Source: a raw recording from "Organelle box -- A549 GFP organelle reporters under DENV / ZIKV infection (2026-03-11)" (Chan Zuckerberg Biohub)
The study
Live A549 human lung adenocarcinoma cells, each well carrying one GFP-tagged organelle marker, were imaged every 6 h on a spinning-disk confocal as uninfected controls or after adding dengue or Zika virus.

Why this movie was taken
It is one of 9 fields from dengue well C4 with the ribosome marker RPL36; Zika (well D4) and uninfected (A4, B4) fields share its layout and contrast. The collection allows organelle markers to be compared across conditions; this field was not chosen for any event. Left: GFP-RPL36, maximum projection that may not span the whole cell depth, gamma 0.7, brightest parts may saturate. Right: label-free phase of the same field, one plane. 0.353 µm per pixel. Only 4 frames, at 0, 6, 12 and 18 h after the first; filming began a few hours after virus was added, exact delay and dose not given. No channel shows which cells are infected. Cells can move, divide or detach unseen between frames. No correction for bleaching, drift or focus was added. Fields of one well may overlap and are not independent replicates.

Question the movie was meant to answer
Do the distribution and brightness of GFP-RPL36, and the shape and number of the cells, change over 18 h in a dengue-virus-treated well, and does any change differ from uninfected and Zika wells?

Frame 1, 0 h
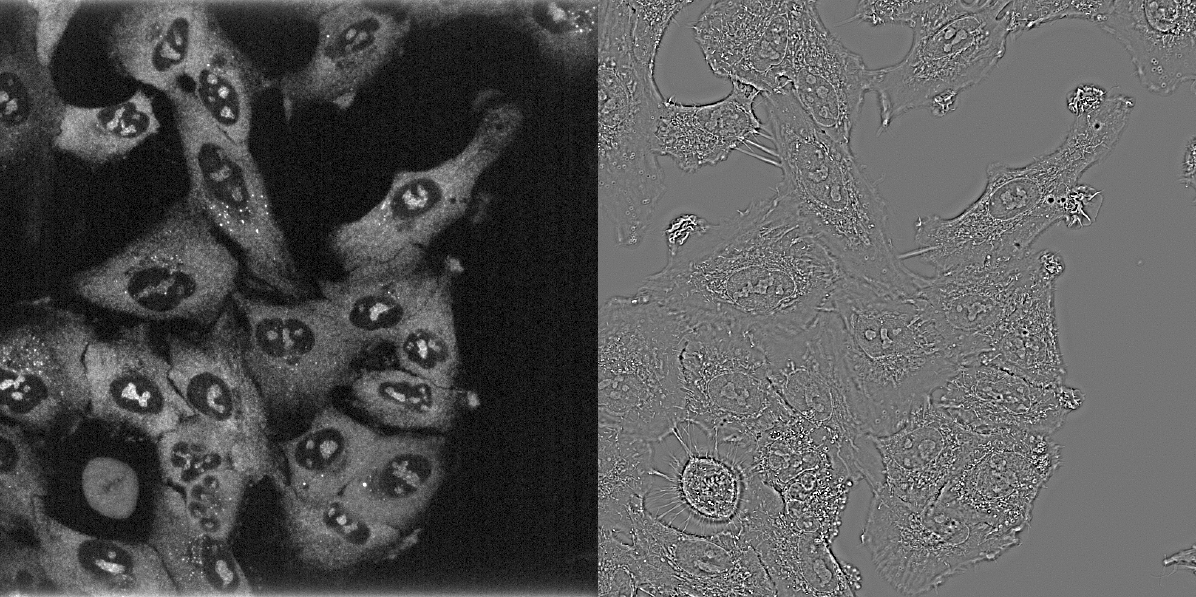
These A549 cells are making and using ribosomes, and GFP-RPL36 marks both ends of that process. RPL36 is a protein of the large (60S) subunit: it is made in the cytoplasm, imported into the nucleus, assembled with rRNA in the nucleolus and exported for translation. Steady traffic along this route explains the bright, lobed nucleoli, dark nucleoplasm and diffusely filled cytoplasm in nearly every interphase cell. Some cells also carry perinuclear puncta, possibly lysosomes or autofluorescent granules; this marker alone cannot identify them.

Dengue's positive-strand RNA genome is translated by host ribosomes at the ER, and work elsewhere shows that dengue can repress host translation. The experiment asks whether infection alters ribosome distribution, ribosome abundance or cell survival.

A few hours after virus addition, most cells are spread and attached, in a loose patch with open space beside it. One cell is in mitosis: it has rounded up on retraction fibres, its nucleolus has dispersed, and RPL36 fills it except for a thin dark bar, most likely the metaphase plate excluding ribosomes. Near it, fragmented, multilobed nuclei still contain nucleoli, suggesting earlier faulty division, which can occur in this cancer line without virus. Nothing here distinguishes infected from uninfected cells.

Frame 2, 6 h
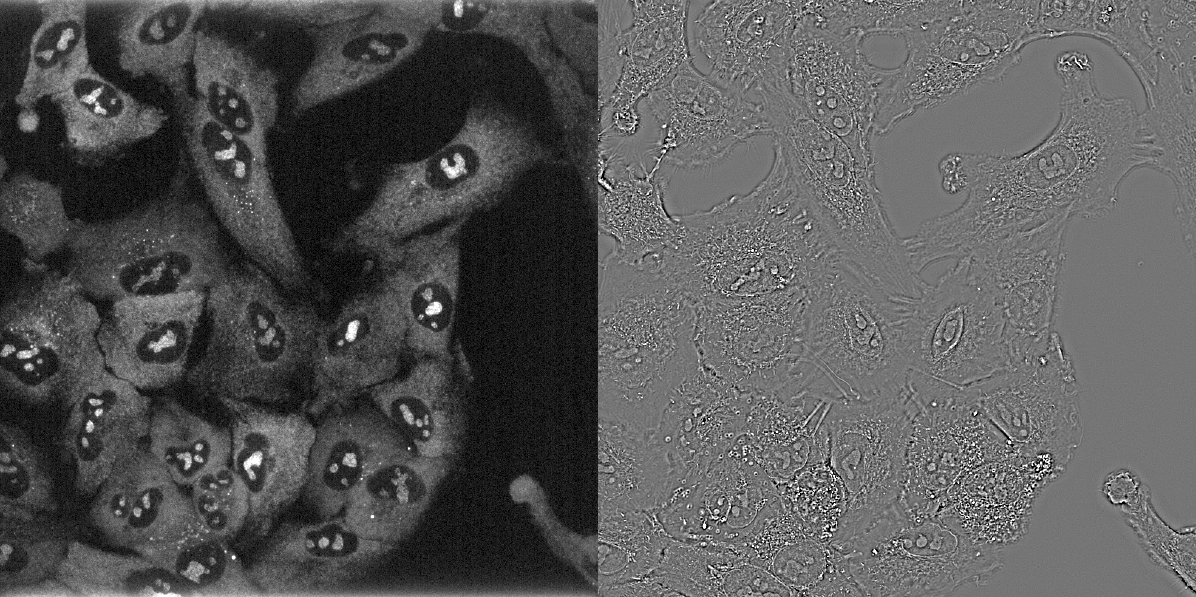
The cells go on making ribosomes: RPL36 still fills compact nucleoli and the cytoplasm in nearly all interphase cells, with no field-wide loss or relocation. Nucleolar brightness varies between neighbours, as it did at 0 h, and fainter cytoplasm in some spread cells may reflect thinning or bleaching rather than fewer ribosomes.

The rounded mitotic cell is gone and flat interphase cells occupy its place. It probably finished mitosis, respread and rebuilt its nucleoli, but division was not seen; the nearby cell with two unequal nuclei cannot be assigned to it.

One cell with a fragmented nucleus persists, its lobes still holding RPL36-positive nucleoli, so it is not obviously dying. In phase it looks compact and coarsely granular, as does another cell near the patch edge, perhaps from stress, vacuolation or crowding.

Migration continues: the elongated cell at the patch margin has broadened into open space, and another is extending in from outside. None of this is specific to dengue.

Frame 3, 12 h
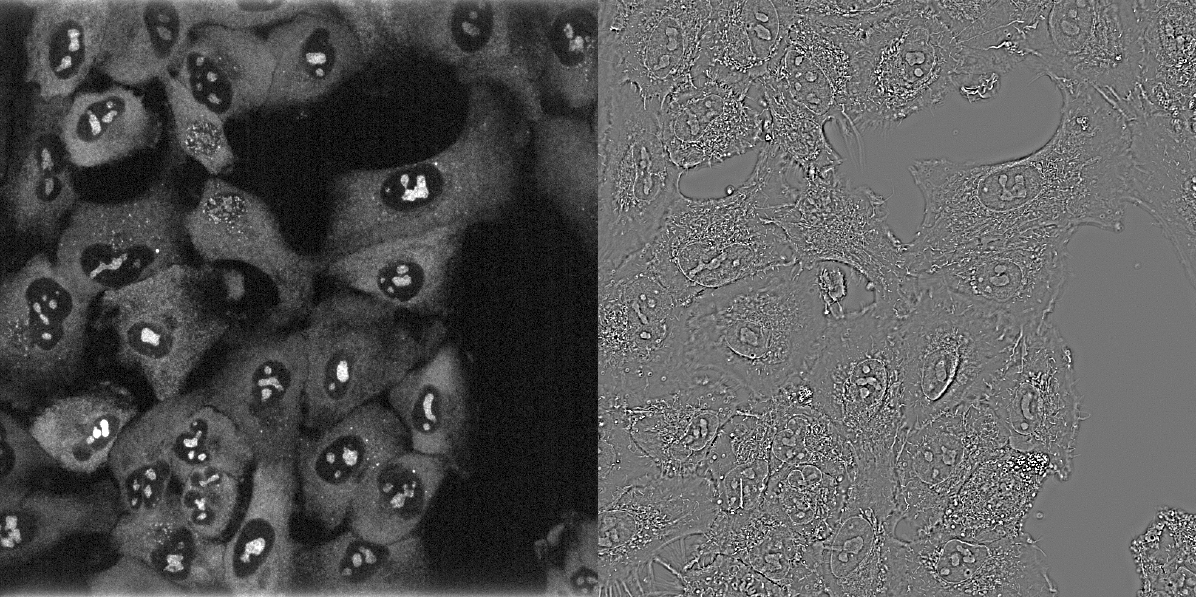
Cell division continues in the dengue-treated well. Where one long, tapered cell inside the patch lay at 6 h (not the migrating margin cell), two neighbouring cells now face each other end to end, and their nuclei hold many small RPL36 foci instead of a few compact nucleoli. They are most likely sisters in early G1. In other human cells, small prenucleolar bodies assemble at the end of mitosis and then coalesce into nucleoli [PMC5705821]. Mitosis itself fell between frames, and nucleolar stress could also scatter nucleoli, but the matched pair favours division.

Elsewhere, compact nucleoli and filled cytoplasm persist, so RPL36 shows no general loss from either pool. The lobed cell that looked coarsely granular at 6 h is now less so and keeps its nucleoli, arguing against progressive death; the granular cell at the patch edge remains.

Beyond the open space, the long process that reached in at 6 h is gone. A compact cell now lies at that border, possibly the same one; its margin is coarse and vesicular, with small RPL36-bearing fragments beside it, as retraction or stress could leave.

The patch has rearranged, and a small opening lies beside the lower sister. It holds a refractile body, probably a cell remnant or rounded fragment rather than a giant nucleus. None of this alone identifies infection.

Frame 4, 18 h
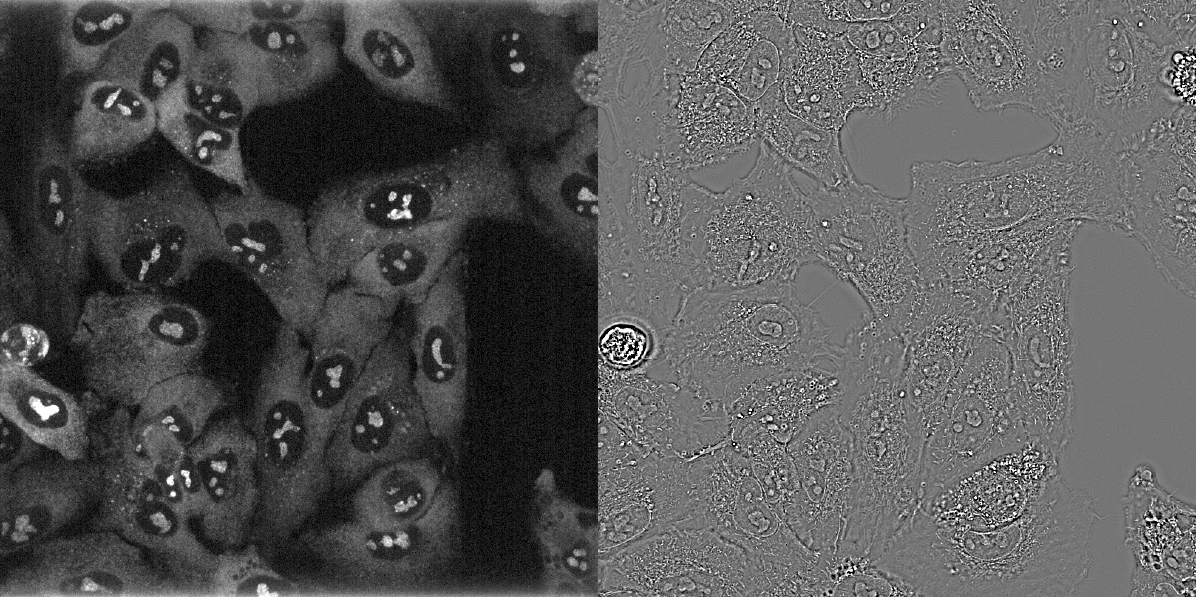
The newborn cells have rebuilt their nucleoli. In the two facing cells, the many small RPL36 foci seen at 12 h are now a few compact, lobed or rod-shaped bodies, which favours recent division over nucleolar stress.

Two border cells now carry clusters of round, RPL36-free spaces about 2 µm across, with coarse granules in phase; both keep nucleoli. These are probably vacuoles, though lipid droplets would also exclude ribosomes. At the same time point another field of this dengue well, and a Zika field, contain cells with much larger vacuole networks that three uninfected fields lack. Zika elsewhere swells the ER into such vacuoles before paraptosis-like death [PMC6971992], so a virus effect is plausible here but unproven.

Most other interphase cells keep RPL36-filled nucleoli and cytoplasm. Among the lobed-nucleus cells, one nucleus now curves round an RPL36-filled body roughly 13 µm wide: perinuclear cytoplasm, an engulfed neighbour or a viral ER compartment could do this, and an uninfected cell also shows an indented nucleus. The granular edge cell persists.

A highly refractile round cell, about 17 µm wide, has RPL36 in clumps and peripheral crescents around dark spaces and is probably dying, since mitotic RPL36 was much more even at 0 h. A second refractile, blebbed body lies at the opposite edge. Either may have drifted in, and uninfected fields contain refractile bodies too. The body in the opening has gone, and a neighbouring cell has spread beside the enlarged gap.

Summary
The A549 cells import RPL36 into the nucleus, assemble it into 60S subunits in nucleoli and export these to the cytoplasm for translation. GFP-RPL36 marked both pools throughout, showing where the protein was, not how fast ribosomes were made or used.

At 0 h, one rounded mitotic cell had dispersed its nucleolus, and RPL36 filled it except for a thin bar, probably the chromosomes. By 6 h it was gone and flat interphase cells occupied its place, so it probably divided. A second division probably fell between 6 and 12 h: two facing cells at 12 h held many small nuclear RPL36 foci, which by 18 h had become a few compact nucleoli, as expected in early G1.

Cells also migrated, spread and remodelled the gaps between them. Lobed nuclei kept nucleoli. At 18 h two border cells contained RPL36-free, probably vacuolar spaces, and one refractile cell with clumped RPL36 was probably dying.

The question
The movie and five comparison fields answer this partly. RPL36 stays in nucleoli and cytoplasm of most cells, without general relocation or loss. Over 18 h the median cell signal here fell about 20%. It fell about 17% in the Zika field and 15% in one uninfected field, but rose about 16–20% in two other uninfected fields and was nearly flat in another dengue field. The nucleolus-to-cytoplasm ratio rose from about 1.7 to 2.0 here and also rose in all three uninfected fields (from 1.0–1.5 to 1.5–1.7). Neither change is therefore specific to dengue, and fields this variable could hide a modest effect.

Cell shape gives the better candidate. At 18 h, cells with large vacuole networks appear in another dengue field and in the Zika field, but not in three uninfected fields; this field has smaller spaces in two border cells. Dividing cells, lobed nuclei and refractile bodies also occur without virus. Cell cover rose from about 63% to 78%, and cover rose in every comparison field, so there is no net cell loss, though entry, exit and unseen division prevent a count of gains and losses. Infected cells are unmarked, translation is not measured, and fields of one well are not independent replicates.

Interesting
1. Two border cells at 18 h hold clustered RPL36-free spaces while keeping their nucleoli. Both viral conditions show a stronger form in other fields and three uninfected fields show none. Zika elsewhere produces ER-derived vacuoles and paraptosis-like death [PMC6971992], so virus-driven ER swelling is plausible; lipid droplets or crowding stress are alternatives. The spaces are clear, their cause is not. Score vacuolated cells blind across all wells, and stain for NS3, an ER-lumen marker and neutral lipid.

2. The granular edge cell was milder at 0 h and became much coarser in phase by 6 h, staying so through 18 h. Its nucleoli were dimmer than the field median relative to cytoplasm at 6 and 12 h (about 1.5 against 2.0–2.3) but typical by 18 h (about 2.0), and they already looked loose at 0 h. Lasting granularity therefore did not bring a lasting nucleolar deficit. It is one cell and infection is unknown. Stain for dengue envelope or NS3, and measure nascent rRNA with 5-ethynyluridine.

3. Lobed nuclei kept RPL36-filled nucleoli through 18 h, and one then curved round an RPL36-filled body roughly 13 µm wide. Dengue and Zika elsewhere gather ER into perinuclear replication compartments [PMC10754076], which could press on a nucleus, but ordinary cytoplasm or an engulfed cell could too, and an indented nucleus also occurs without virus. Confidence is low. Image every 10 minutes with DNA and ER markers, then stain for double-stranded RNA.

